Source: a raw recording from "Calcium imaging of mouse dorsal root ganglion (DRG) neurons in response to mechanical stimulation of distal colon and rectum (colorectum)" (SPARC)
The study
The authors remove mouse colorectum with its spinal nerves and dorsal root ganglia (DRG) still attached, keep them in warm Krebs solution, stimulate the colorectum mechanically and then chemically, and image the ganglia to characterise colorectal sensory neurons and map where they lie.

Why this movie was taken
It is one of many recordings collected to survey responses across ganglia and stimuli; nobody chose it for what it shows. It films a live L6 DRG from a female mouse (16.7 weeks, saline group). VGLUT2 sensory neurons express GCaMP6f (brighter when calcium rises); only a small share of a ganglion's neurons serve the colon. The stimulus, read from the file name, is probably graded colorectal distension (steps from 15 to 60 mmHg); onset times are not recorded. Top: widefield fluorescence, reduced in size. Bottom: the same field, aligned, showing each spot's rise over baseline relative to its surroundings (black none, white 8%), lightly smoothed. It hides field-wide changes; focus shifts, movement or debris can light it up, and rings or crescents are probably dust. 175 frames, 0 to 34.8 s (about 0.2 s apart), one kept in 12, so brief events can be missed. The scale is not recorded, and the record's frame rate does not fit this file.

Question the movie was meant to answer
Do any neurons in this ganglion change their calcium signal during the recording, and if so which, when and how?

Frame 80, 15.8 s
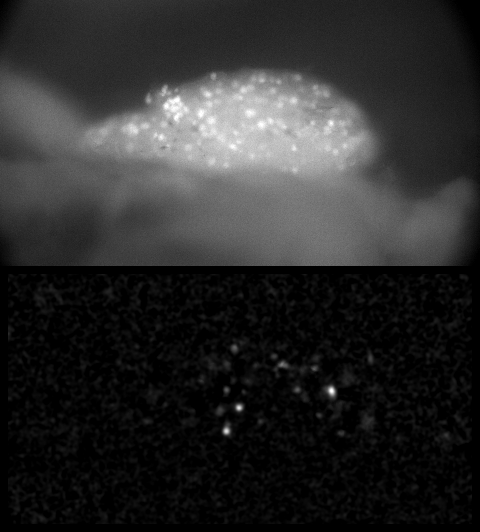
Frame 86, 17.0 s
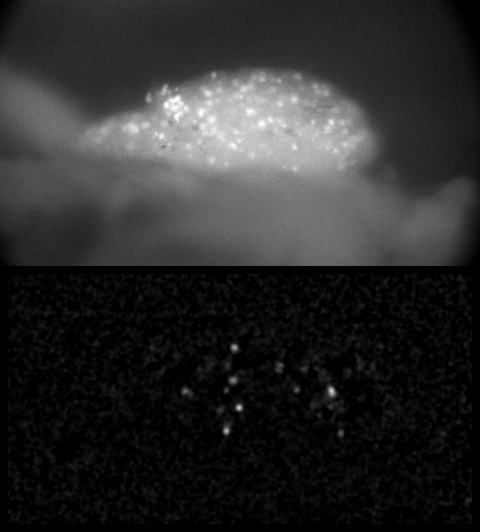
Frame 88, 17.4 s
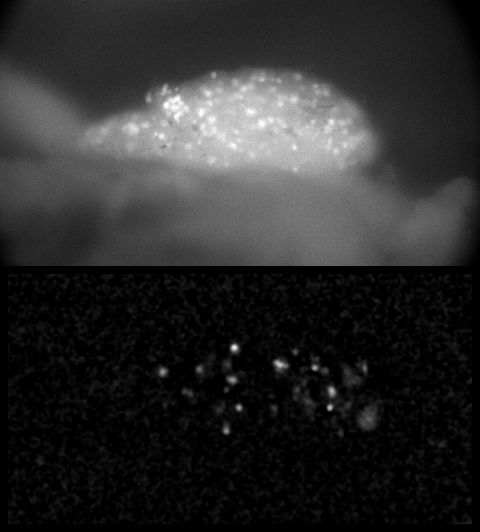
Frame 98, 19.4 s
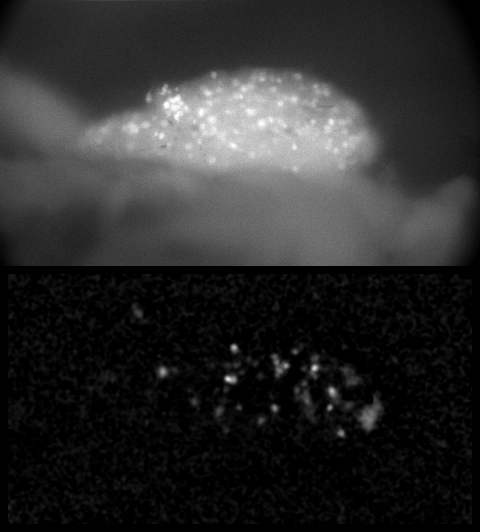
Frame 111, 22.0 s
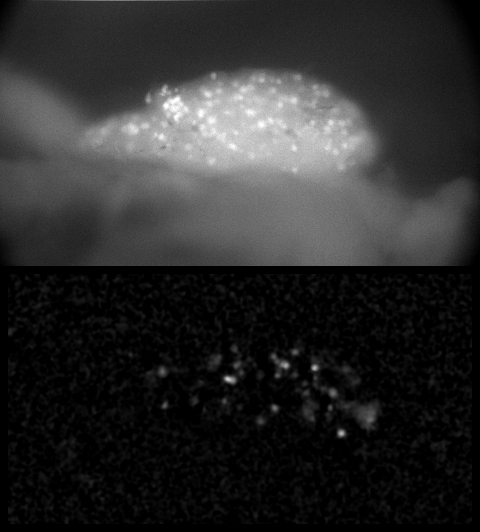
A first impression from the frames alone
A neuron re-brightens after each of the last three releases, before the next step. In the frames this soma is weak near the second release (15.8 s) and clear at 16.8 s. It is faint at the third release (22.0 s) and distinct at 22.6 s, and dimmer at 28.8 s than at 29.6 s after the fourth. Each rise comes roughly 0.6-1.5 s after the ganglion moves back, while step-following cells are fading. It also strengthens early in steps 3 and 4. The notes call these independent bursts. The repetition raises the possibility of an off or on-off response, for example to muscle contraction or recoil after deflation, which would be unlike the sustained stretch responses around it. It also peaks at other times within steps, so a free-running burster that happened to coincide is still a serious alternative.

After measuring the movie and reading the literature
A pulsing nerve cell, perhaps not release-triggered
One nerve cell of 69 active spots in a mouse sensory ganglion gave a brief calcium pulse within about a second of all four releases of gut pressure, but it also gave ten or so pulses during the pressure steps and three during gut flow, so a cell pulsing on its own schedule cannot be told apart from one that signals release.

The test that would settle this, the same focused cell over many releases with variable gaps and recorded gut pressure, cannot be run on these files. The claim therefore concerns one cell, four releases and one movie.

Sensory neurons that serve the colon mostly raise their calcium while the gut is stretched. The first reader noticed one near the upper edge of the ganglion that brightens just after the last three releases. That is real. In the registered raw film it rises from 6.1 to 11.8%, 3.0 to 12.2% and 9.2 to 16.1% after releases two to four. A smaller rise follows the first release, making 4 of 4, or 3 of 4 with the strictest detector. Tissue shift is too small to explain the rises. Most other sites stay flat, although up to 4 of 68 also rose at a given time, one of them about 11 px away.

What the pulses mean is open. Ten of the cell's 14 detected pulses fall inside steps 2-4, at about the same rate as in the gaps. Each resembles the short transients that the source group links to single action potentials. In another film at the same focal layer, with flow along the lining and no distension steps, the cell pulses three times. It does not need release to fire, although flow itself may have driven it. A window like the one after release would catch a pulse about half the time, so three hits arise by chance at about 0.14 and four at about 0.07. The cell was also picked from 69 sites after looking.

Some measurements point the other way. Shuffling the intervals gives 0.025-0.058 for four releases. Sliding the release pattern through the film finds three hits out of three only at the releases and at the step onsets. The cell began firing just after the first release. These fit an on-off response, and I raised its probability to about 22%. The onset locking rests on pulses at 3 of 4 steps, was tested afterwards, and failed when the pulse on the onset frame was excluded.

Nothing supports a wider group: 0 of 96, 129 and 56 sites in the other distension films pulsed after three or more releases, but this cell is out of focus there.

My best explanation is a repetitively active afferent whose pulses happened to follow release (about 60%). Gut-wall contraction (13%) is untested. Repetitive discharge of colonic afferents is already described. Only the possible release timing would be new, and I found no release class in the text I read; the figures were not visible.

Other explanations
1. On-off response to distension, about 22%. For: 4 of 4 releases; onsets of 3 of 4 steps (2-4) within 0-0.3 s, circular p 0.01-0.04 (post hoc, with a partly hand-made pulse list); the comb result. Against: nothing at onset 1, in-step pulses, shear pulses. The first onset test gave p about 0.96 because it excluded the 10.4 s pulse as falling on the onset itself, so this test is fragile.
2. Gut-wall contraction, recoil or refilling, about 13%. No pressure or contraction record: untested. No ganglion movement accompanies the in-step pulses checked away from step edges, but that is a poor monitor.
3. Motion, focus or neighbour spill, about 3%. Against: small shifts and quiet annulus; same spot pulses in a nearly motionless shear movie. Partial caveat: x230 y92 rises near 22.6 s, but stays up whereas the target falls.
Remaining 2%: other.
Population: 1 of 69 sites here, the selected cell, had pulses after at least 3 of 4 releases at the main threshold; 0/96, 0/129 and 0/56 in other distension movies. At the loosest threshold it is 2 of 69 here and still 0 elsewhere. Few other sites pulse often (2 of 69 with at least 8 events), so few could test chance hits. Onset cells 7, 7, 3 and 3 show the detector works, though step motion may add to these. In-step control windows gave 0-1 here, 0-2 elsewhere.

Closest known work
Nearest: PMC3791392 (opened, passages): ongoing calcium transients in mouse colonic spinal afferent endings under held stretch with muscle paralysed. Same: repetitive pulses. Differs: endings, not cell bodies; release not examined in the passages read. Left as new: only the possible 4-of-4 post-release timing in one cell.
PMC6513768 (opened, partly): same kind of preparation and steps; GCaMP6f pulses follow single action potentials up to 4 Hz; four classes, no release class in the text read.
PMC7991386 (opened, partly): source paper; transients of about 1.3 s; no off-response in the text read.
PMC5739434 (opened, passages): rat bladder afferents and transient contractions; relevant to rival 2.
PMC11017743 (not opened; abstract): spontaneous calcium transients in DRG neurons in vivo.

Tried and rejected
Motion, focus, spill. Population off-response. lyr2_2: weak 3-4% slow signal 1-2 px away, no detected pulses, probably defocused; not used. No signal at the site in lyr0_2, lyr3_2 and shear lyr2_3. Literature searches on off-responses and in-series receptors gave no direct match.
Could processing have produced it? The lower panel is smoothed and background-subtracted, so I measured the registered upper panel; the pulses remain. There is no projection in time. The movie is reduced in size, 8-bit and keeps 1 frame in 12, so single pulses may merge or be missed and delays are good only to about 0.2 s; this should not create pulses lasting several frames.

